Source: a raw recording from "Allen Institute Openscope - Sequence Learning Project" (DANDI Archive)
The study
Head-fixed mice on a running wheel passively watch three 2 s greyscale natural movie clips (A, B, C) while two-photon microscopy images four visual cortical areas. It asks whether neurons come to predict a learned sequence, and whether this is common to several areas.

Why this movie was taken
It is one of many recordings, not chosen for what it shows and possibly uneventful. Awake male mouse 683238 (100 days; Cux2-CreERT2;Camk2a-tTA;Ai93) expresses GCaMP6f, brighter when a cell fires, in upper-layer excitatory neurons. Primary visual cortex, 163 µm deep, 62 min into its first recorded training session, in the random-order block after 500 A-B-C repeats. Left: fluorescence, fixed contrast. Right: dF/F against each pixel's median in this clip, 0% black to +26% white, so steady brightness does not show. Flickering speckle is noise. 142 frames, about 0.42 s apart, each averaging 4 raw frames; 59.32 s; pixels 1.2 µm. Motion-corrected by the authors, cropped, shrunk, smoothed. Onsets (s): grey -1.2, 6.8, 16.8, 28.8, 42.8, 46.8, 48.8, 58.8; A 2.8, 18.8, 20.8, 24.8, 32.8, 34.8, 38.8, 44.8, 54.8; B 4.8, 12.8, 14.8, 26.8, 30.8, 52.8; C 0.8, 8.8, 10.8, 22.8, 36.8, 40.8, 50.8, 56.8. Recorded running speed: 0 throughout.

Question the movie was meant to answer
Which cells, if any, change in brightness, when, and is there any relation to the clips or grey screen?

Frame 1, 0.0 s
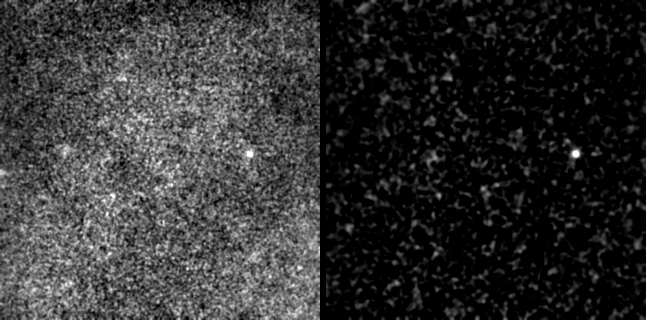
The system is a sheet of layer 2/3 in primary visual cortex, where Cux2-lineage excitatory neurons receive visual input from thalamus and layer 4, plus local and feedback connections. When one of these neurons fires, calcium enters through voltage-gated channels and GCaMP6f brightens, then fades over several hundred milliseconds, so the signal is a slowed trace of spiking. Upper-layer firing is usually sparse, with each cell driven by particular image features. Hundreds of A-B-C repeats may have altered these circuits, and random order could reveal responses tied to clip content, or to what is expected next. One minute gives only a few trials per clip.

The mouse is stationary and has faced grey for 1.2 s, and nearly the whole population is quiet. One compact structure is active, at or above 26% over its median. It looks small for a whole soma, so it may be the top of a cell body or an apical dendrite cut across. Its firing is either spontaneous or left over from earlier input; a single frame cannot say when it began. A faint ring nearby, toward the middle of the field, could be a weakly active soma with a dim nucleus, but it barely exceeds noise. Other spots bright only in raw fluorescence mark steady GCaMP, not activity.

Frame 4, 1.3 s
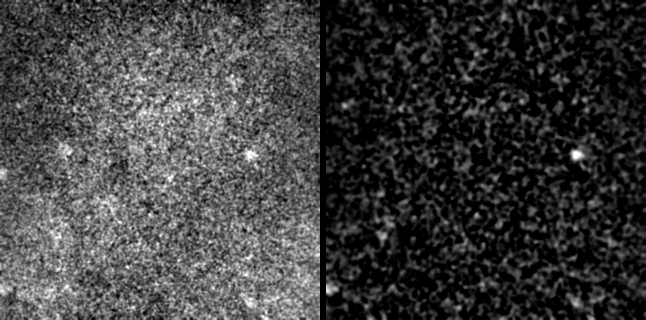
The cortex begins to respond, probably to clip C, which replaced the grey screen at 0.8 s. At 1.3 s, about half a second in, dF/F has risen slightly across most of the field, and a few compact spots stand out, mainly near the field's lower edge. The diffuse rise is probably neuropil, the mesh of dendrites and axons whose summed calcium follows population input. The spots may be somata or dendrites beginning to fire, but one frame is weak evidence. A change in arousal, a slight focus shift or screen light reaching the detector could also lift the whole field.

The compact active structure stays bright through the late grey, looks a little weaker at 0.8 s, then is strong and broader at 1.3 s. A single brief GCaMP6f transient should have faded more by now, so this cell probably keeps spiking. Its activity preceded C, so C did not start it. The faint ring noted earlier did not persist and was probably noise.

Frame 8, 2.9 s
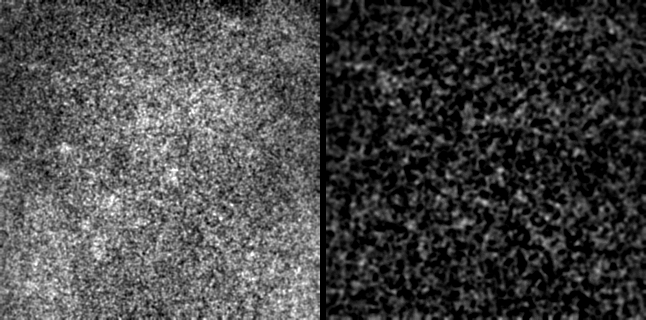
A second neuron near the centre of the field fires during clip C. It is near baseline at 1.3 s, bright at 1.7 s (about 0.9 s into C), still bright at 2.1 s and lost in the noise by 2.5 s. That fast rise and sub-second fade fit a short spike burst read out by GCaMP6f. A particular feature midway through C may have driven it, but spontaneous firing fits equally well; the test is whether it recurs about 0.9 s into later C trials.

The first active cell stays strong through 2.1 s, dims at 2.5 s and is nearly gone at 2.9 s, so its spiking probably stopped around 2.1 s, before C ended at 2.8 s.

The faint spots near the lower edge did not last, so they are weak evidence of a response to C. The diffuse rise did last: the whole field stays about 1 to 2% above its median throughout C and reaches nearly 3% at 2.9 s, just as A begins. Neuropil driven by the clip could sustain such a rise, although a single trial cannot exclude arousal, focus or screen light.

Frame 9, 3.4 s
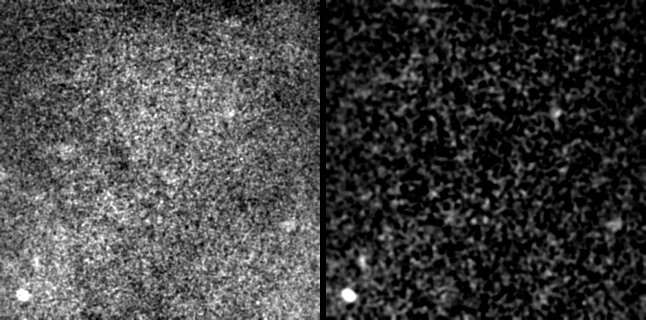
A strong burst begins early in clip A in a neuron near the field's lower corner. This cell is indistinguishable from background at 2.9 s, but by 3.4 s it exceeds the 26% ceiling and stands out even in raw fluorescence. GCaMP6f rises that quickly when several spikes arrive close together, so the cell probably fired a burst within about 0.6 s of A's onset. That delay suits visual drive through thalamus and layer 4, but the burst could also be spontaneous. The next A trial, at 18.8 s, gives a first test.

Three weaker spots, one just beside this cell and two on the far side of the field, also appear in dF/F. They may be other neurons or dendrites recruited by the same images, but a single frame leaves them tentative.

The slight field-wide lift at 2.9 s has not grown, so A recruits at most a few cells here, with no clear population-wide rise, as expected for sparse layer 2/3 coding.

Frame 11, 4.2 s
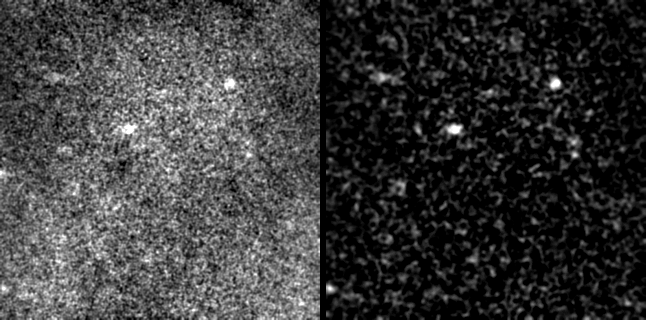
Different neurons take over as clip A runs on, so activity passes between sparse cells. The corner cell has faded sharply by 3.8 s and is gone by 4.2 s, as expected if its burst ended soon after 3.4 s and GCaMP6f then lost calcium. One of the tentative far-side spots strengthens at 3.8 s before vanishing, so it was probably a real cell or dendrite; the other two did not persist. A structure at the field's edge beside the corner cell appears at 3.8 s and remains at 4.2 s.

Two further cells, both in the upper half of the field, jump from background to strong signal by 4.2 s, about 1.4 s into A. A patch near the upper corner also brightens over two frames. Such a succession could reflect cells tuned to features that appear at different moments in the clip, though independent spontaneous bursts would look alike in one trial. The field-wide lift has not continued, which argues against broad recruitment.

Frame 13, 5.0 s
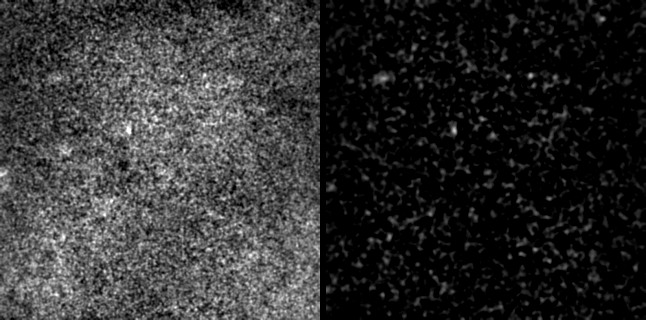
The activity that appeared late in clip A winds down, with each cell on its own schedule. The cell nearer the middle of the field falls sharply between 4.2 and 4.6 s and leaves only a weak remnant at 5.0 s, as expected if a short burst had already ended. The other upper-half cell stays near the ceiling through 4.6 s, then is nearly lost by 5.0 s; it probably fired later or longer, although clipping at 26% hides its true peak. The edge structure also fades out, while the broader patch near the upper corner persists weakly, perhaps a soma still firing at a low rate.

Clip B starts at 4.8 s, too recently for much visually driven calcium to have accumulated, and no new cell stands out. The whole field is slightly dimmer at 5.0 s. Lower neuropil activity could explain that, but so could a small focus shift or less screen light, either of which might exaggerate the cells' final drop.

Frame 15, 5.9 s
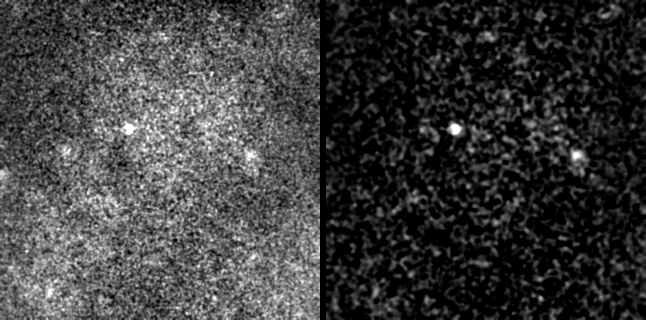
Two neurons fire strongly midway through clip B. The compact cell in the upper half of the field, the one nearer the middle that was active late in A, holds only a weak signal at 5.0 and 5.5 s, then jumps to the ceiling by 5.9 s. A remnant decaying from A would only have faded, so this cell must have fired a new burst, about 0.7 to 1.1 s into B. Firing in both clips argues against selectivity for A, though the two could share a feature it prefers, or it could simply be firing spontaneously.

The second neuron, on the far side of the field, goes from background at 5.0 s to faint at 5.5 s and strong at 5.9 s. It lies at the same place as the cell that was active from grey into clip C, so it is almost certainly that neuron firing again. Activity in grey, C and now B gives no hint that it prefers one clip. The B trial at 12.8 s will test both cells, near 13.9 s.

The patch near the upper corner has faded. A ring near the opposite, far upper corner, faint from 5.5 s, may be a weakly active soma, about 0.7 to 1.1 s into B. The field brightens by about 2.5% between 5.0 and 5.9 s as B runs on; neuropil driven by the clip could do this, though one trial cannot exclude focus or screen light.

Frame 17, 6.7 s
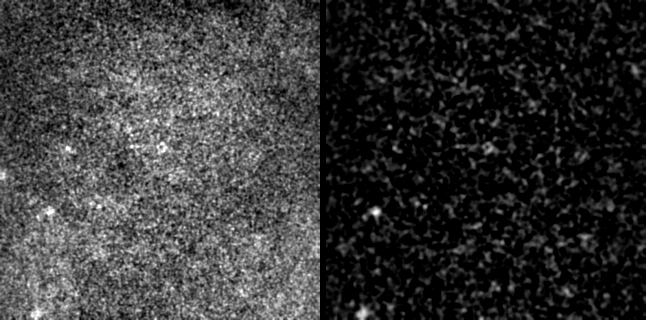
Activity passes to different structures as clip B ends. At 6.3 s, 1.5 s into B, a compact structure at the far edge of the field jumps from background to near the ceiling, then fades over the next two frames like a short burst. A cell just beyond the centre brightens weakly in the same frame. The compact upper-half cell spreads and weakens at 6.3 s and is lost by 6.7 s. The far-side cell drops to about a third within one frame. Strong cells earlier in the clip fell similarly fast once they stopped spiking, so no brain movement is needed to explain this, and the steady GCaMP structures keep their contrast.

By 6.7 s, about 1.9 s into B, two other structures are bright: a compact cell in the lower part of the near side, which was already rising at 6.3 s, and another at the near end of the lower edge. They precede the grey screen at 6.8 s, so grey did not trigger them. Late B content or spontaneous bursts could have; B at 12.8 s gives a test near 14.7 s.

A faint ring near the centre may be a weakly firing soma whose nucleus excludes GCaMP. The ring near the far upper corner at 5.9 s did not persist.

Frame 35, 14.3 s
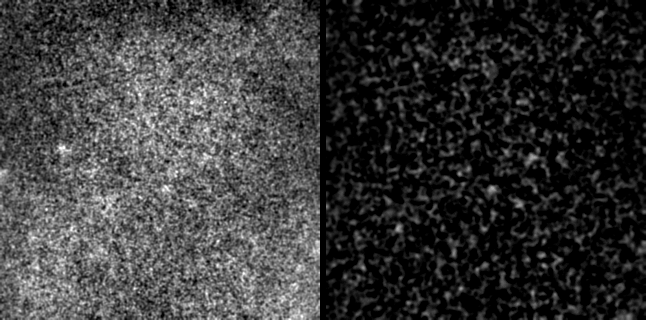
The population stays sparse across grey, two C trials and the start of B, with single cells or dendrites firing in turn. The lower compact cell decays to near baseline by 7.6 s and returns weakly at 8.0 s, so it fired again during grey. A structure at the lower edge fires at 8.4 s, 1.6 s into grey, and is gone a frame later, so firing needs no movie. The longest event is in the lower part of the far side: a compact neuron or dendrite rises about 0.6 s into the second C, is near the ceiling at 12.2 and 12.6 s, and fades at 13.0 s, just after B starts. It was silent in the first of these two C trials, so C alone does not explain it.

The central cell that fired 0.9 s into the first C stays silent in both C trials, which argues against a reliable C response. A near-side structure in the lower half brightens briefly at 11.8 s, 1.0 s into C.

In B, a cell near the far upper corner is strong at 13.5 s, 0.7 s after onset, at the place and phase of the ring seen in the first B. The cell just beyond the centre brightens at 14.3 s, 1.5 s into B, again matching the first B. These are the first hints of clip-locked responses. By contrast, neither of the two cells that peaked 1.1 s into the first B fires at 13.9 s, when an upper and a lower structure are active instead.

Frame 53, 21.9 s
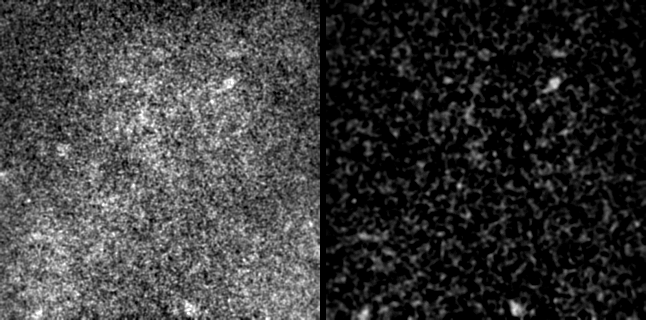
Cells tied to particular clips begin to stand out from sparse, shifting activity. In the second of two consecutive B trials, the cell near the far upper corner brightens at 15.6 to 16.0 s, 0.8 to 1.2 s after onset, and the cell just beyond the centre at 16.4 s, 1.6 s after onset. Both did the same in the two earlier B trials, so B content probably drives them at different moments. The two cells that peaked 1.1 s into the first B are silent again.

A narrow structure in the upper half, perhaps a dendrite or soma edge, is active at 16.8 s, too early for grey to have driven it. A neighbouring cell is bright at 18.1 s, 1.3 s into grey, so other firing needs no movie.

In A, no corner burst recurs at 19.4 s, which argues against a reliable early-A response in that cell. A structure at the lower edge rises at 19.8 s and reaches the ceiling at 20.2 s, 1.4 s into A. The farther of the two upper-half cells that fired late in the first A then reaches the ceiling at 20.6 s, 1.8 s into this one. It weakens at 21.0 s and is strong again at 21.5 and 21.9 s, so it probably fired anew in the second A. The same lower-edge structure and another near the near end of that edge are bright at 21.9 s, 1.1 s into A. A content could drive all three.

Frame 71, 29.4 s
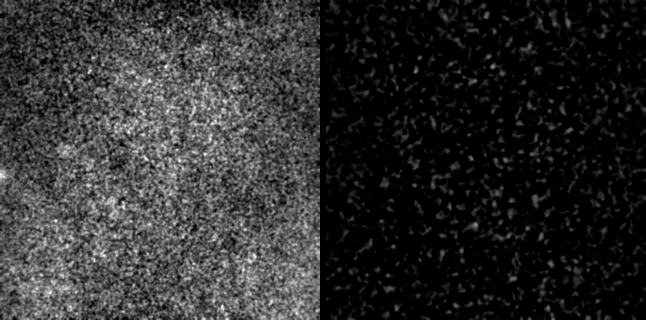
Clip-related firing continues through C, A and B, then the sheet falls quiet in grey. The upper-half cell stays active through the second A, to 22.7 s. The other upper-half cell that fired late in the first A joins it at 22.3 s, 1.5 s after onset, and is still bright at 22.7 s. It has now fired in two of three A trials, but also in B. Early in C, a compact near-side cell with a trace already at 22.3 s brightens at 23.1 s and reaches the ceiling at 23.6 s, 0.8 s into C. Two more structures, one on the far side and one near the lower edge, are strong in that frame. All fade within about a second.

In the next A, the farther upper-half cell is silent through 26.1 s, then jumps to the ceiling at 26.5 s, 1.7 s after onset, and falls back in one frame. It has fired late in all four A trials and in no B, C or grey period, so late A content probably drives it. Both A-A order and chance become less likely explanations, since this A followed C. The lower-edge structure at the near end is weakly active at 25.7 to 26.1 s.

B brings only faint signals, about 0.5 to 1.0 s in at the far upper corner and barely any in the cell just beyond the centre. The field dims by about 1% during A and early in grey, and brightens during B, as in earlier trials of each, so neuropil following the screen is more likely than focus.

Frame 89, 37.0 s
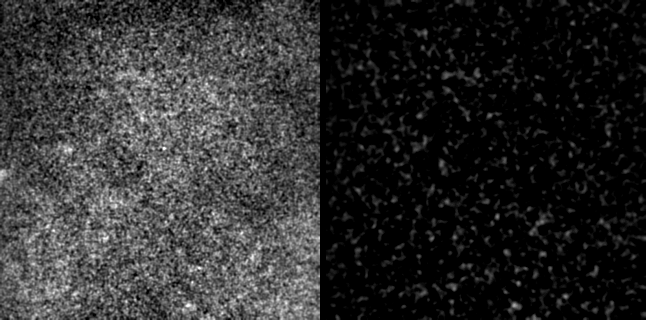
The clip-linked cells fire again, each in its own clip. In B, the cell near the far upper corner is active at 31.6 s, 0.8 s after onset, and the cell just beyond the centre reaches the ceiling at 32.4 s, 1.6 s after onset. The corner cell has now signalled in all five B trials and the other clearly in four, at nearly the same moments, while neither has fired in A, C or grey. Repeated timing of this kind is what a neuron driven by one feature in the clip should show.

In the two A trials that follow, the upper-half cell is silent until a weak signal at 34.5 s, 1.7 s into the first A. It is active at 35.3 to 36.2 s, about 0.5 to 1.4 s into the second, and gone by 37.0 s. It has thus fired in all six A trials so far and in no other condition. As in the earlier A-A pair, it fires earlier in the second A than in A trials that follow other stimuli. Carry-over from the first A or a response to the unexpected repeat could explain that shift, but two cases are too few to decide.

One lower-edge structure joins at 35.8 s and the near-end one only weakly; the first is also faintly bright just after C begins. A cell between the two upper-half cells fires once at 36.2 s. A lower near-side cell shows small signals at 31.6 and 33.2 s, in B and in A, so it is not tied to A.

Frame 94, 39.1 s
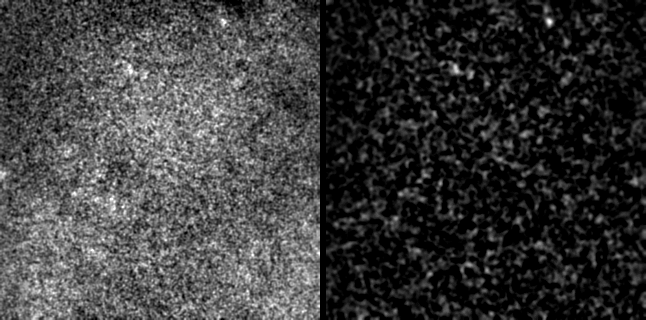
Firing passes between different sparse cells through clip C. A near-side structure in the lower half brightens at 37.9 s, 1.1 s into C, and is weaker but still present at 38.3 s, a plausible GCaMP6f decay. The same site was briefly active 1.0 s into the C trial at 10.8 s but not at this phase of the C trials at 8.8 and 22.8 s, so it is a tentative, unreliable C response. The central cell that fired 0.9 s into the first C stays silent, so that burst was probably spontaneous or depended on brain state.

Two compact cells in the lower half, on opposite sides, begin to rise at 38.3 s and peak at 38.7 s, the far one near the ceiling. They precede A's onset at 38.8 s, so A did not drive them; late C might have. The near one is the cell that fired early in the C trial at 22.8 s, though at a different phase. Both drop sharply by 39.1 s, much as other strong cells do when spiking stops, so no loss of focus is needed.

By 39.1 s, two upper-half structures brighten, one near the upper edge. At only 0.3 s into A, early A, late C or spontaneous firing could explain them.

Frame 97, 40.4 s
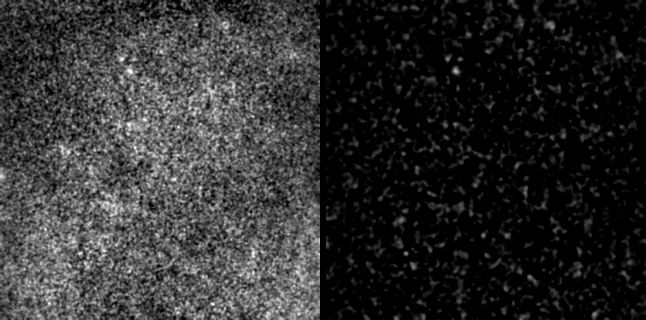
The upper-half cell that fired late in every earlier A trial stays silent this time. It shows nothing through 40.4 s, 1.6 s into A, the phase at which it was strong before. This A followed C, the trained order, but so did the A trials at 2.8 and 24.8 s that it answered, so trained order alone does not silence it. Its response is probably variable in strength, as layer 2/3 responses to natural movies often are: in repeated movies their firing episodes keep precise timing while their size changes (PMC8397750).

Two other upper-half sites fade and return. The one nearer the middle weakens over 39.5 and 40.0 s and is clear again at 40.4 s; the one near the upper edge is lost by 40.0 s and weakly visible at 40.4 s. The steady GCaMP structures keep their place and contrast throughout, so movement out of the focal plane is unlikely. A second small burst in each is the simpler reading, and the return supports real structures rather than noise.

The near-end lower-edge structure is faint at 39.5 s, 0.7 s into A, but the corner cell does not fire. The whole field dims by about 2% between 39.1 and 40.4 s, as it has in each earlier A trial, so neuropil that declines through A is more likely than focus.

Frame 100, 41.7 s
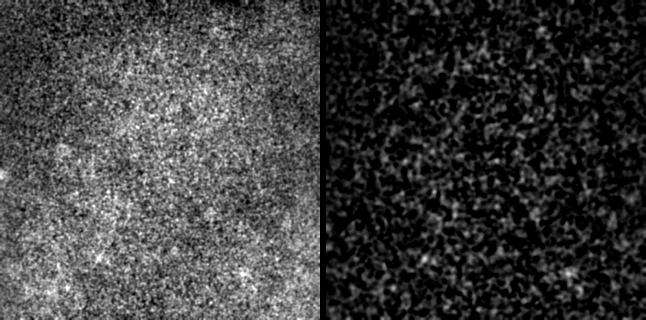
The late-A activity ends, and a weak rise spreads across the field as clip C begins. The two upper-half sites are lost by 40.8 s, just as C starts, probably as GCaMP6f decays after small bursts. The late-A cell stays silent to the end of the clip, so this A passes without its usual response.

The diffuse dF/F is already higher at 40.8 s, too early for C to have driven it, then grows to about 1.5% above the median by 41.7 s without outlining particular cells. The field also brightened during the first second of each earlier C trial and dimmed through each A. That repetition makes neuropil calcium following the clips the best explanation, with some recovery from the low end of A.

By 41.7 s, 0.9 s into C, two compact structures in the lower half, on opposite sides, stand out moderately, also in raw fluorescence. They may be neurons starting to fire, but one frame leaves this tentative. The central cell that fired at this delay in the first C shows no strong signal, and a faint spot near the centre at 41.2 s does not last.

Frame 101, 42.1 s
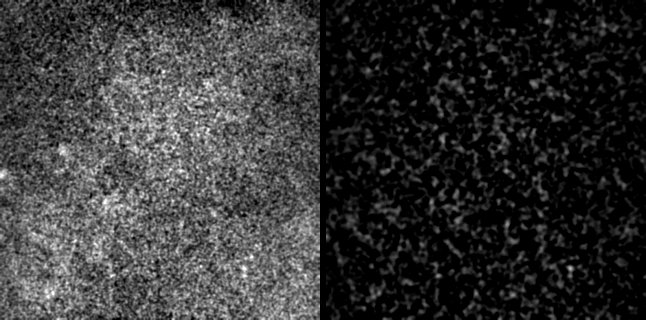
The sheet falls quiet again while clip C is still running, and only one of the two tentative lower structures holds any signal. At 42.1 s, 1.3 s into C, the one on the far side remains faintly visible, smaller and weaker. This fits a real soma or dendrite whose GCaMP6f is decaying after a small burst. Its partner on the opposite side is lost in the noise, so it was either a very brief event or a chance fluctuation. The near-side structure that fired about 1 s into the C trials at 10.8 and 36.8 s shows a small signal now, at a similar phase, which keeps a weak C response possible.

The diffuse rise has largely reversed, before the grey screen at 42.8 s. Most earlier C trials also peaked around 0.5 to 1.3 s and then fell while the clip continued, so this time course fits neuropil driven by particular content in C better than a chance focus shift. The change is only 1 to 2%, so few cells need take part, and no new cell fires strongly.

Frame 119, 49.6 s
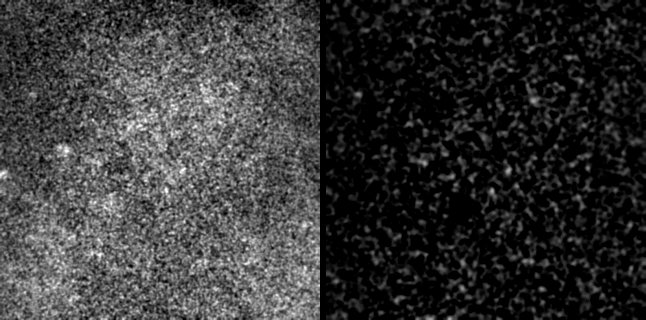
The sheet fires briefly just after the screen turns grey, then stays quiet through clip A and two grey periods. At 43.3 s, 0.5 s into grey, three compact neurons or dendrites are active: one in the upper half, one toward the far side, and the lower far-side structure from 41.7 s. That last one had nearly faded by 42.5 s, rises by 42.9 s and is now brighter, so it fired again. Grey onset could have driven them, but so could late C or spontaneous firing. The upper one holds its signal through 44.2 s, so it probably kept spiking; all are lost by 44.6 s.

In A from 44.8 s, the upper-half cell that fired in the first six A trials is silent throughout, for a second A in a row, and neither lower-edge partner fires. This A followed grey, as did the one at 18.8 s that it answered, so the preceding stimulus does not explain the silence. A drop in responsiveness, through adaptation or arousal, is possible.

The field dims through A and on into grey, reaching about 2% below its median at 47.5 s, then recovers by 49.6 s with the screen still grey. The recovery shows that slow, clip-independent changes also act on the field. Weak central and lower-edge spots remain tentative.

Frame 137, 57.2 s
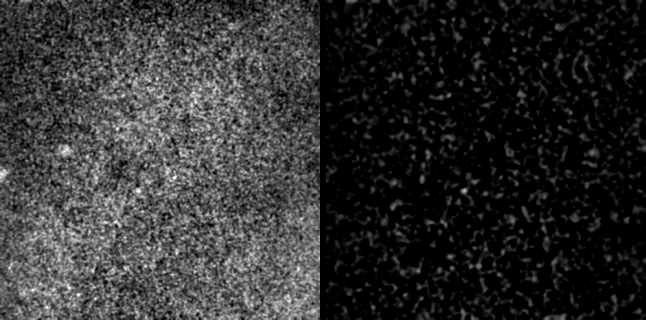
The sheet fires sparsely across C, B and A, and a B-linked cell responds once more. A compact neuron or dendrite low on the far side is near the ceiling at 50.9 s, only 0.1 s after C replaced grey. C could hardly have driven spikes that soon, so its burst probably began in grey. A cell in the upper half rises at 51.3 s, is strong at 51.7 s, 0.9 s into C, and fades as a ring, as expected of a soma with a dim nucleus. The near-side structure with the tentative C response brightens at 51.7 s too, and the compact near-side cell active in two earlier C trials follows at 52.2 to 52.6 s.

In B, the cell just beyond the centre is strong at 54.3 s, 1.5 s after onset, matching its earlier B trials, and is gone by 55.1 s. The far upper corner cell shows only a weak signal at 53.4 to 53.9 s. Both B cells have stayed silent outside B.

In A, the near-end lower-edge structure is active from 55.1 to 56.0 s and its partner at 56.0 s, 1.2 s after onset, which supports a weak A preference in that pair. The upper-half A cell is silent for the third A running. A different structure at the far end of the lower edge fires strongly at 56.4 s and is gone a frame later. Early in the last C the sheet is quiet.

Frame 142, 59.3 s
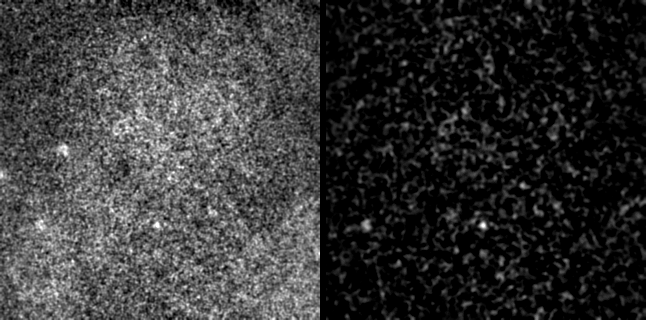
The sheet is nearly silent through the last C trial, then two structures become active just after the screen turns grey. During C, a lower-edge patch is faint at 57.6 and 58.1 s and gone by 58.5 s; it lies at the structure that was active in several A trials, so its preference for A is not exclusive. The near-side structure with the tentative C response brightens again at 58.1 s, 1.3 s after onset. It has now shown a signal about 0.9 to 1.3 s into five of eight C trials, so a weak C response is likely but not secure. The central cell that fired 0.9 s into the first C is silent again.

By 59.3 s, 0.5 s into grey, a compact neuron or dendrite in the lower middle of the field brightens within one frame, in raw fluorescence too, as expected of a short burst. It also fired at 13.9 s, 1.1 s into B, so grey is not its only occasion. A weaker near-side spot joins it. The recording ends before any decay is seen.

Over the minute, most cells fired once or twice with no consistent link to the screen, but three repeated at a fixed moment in one clip. Two fired only in B: the far upper corner cell about 0.7 s in, at least weakly in all six trials, and the cell just beyond the centre about 1.5 s in, clearly in five. One upper-half cell fired only in A, in the first six of nine trials, usually from about 1.4 s on.

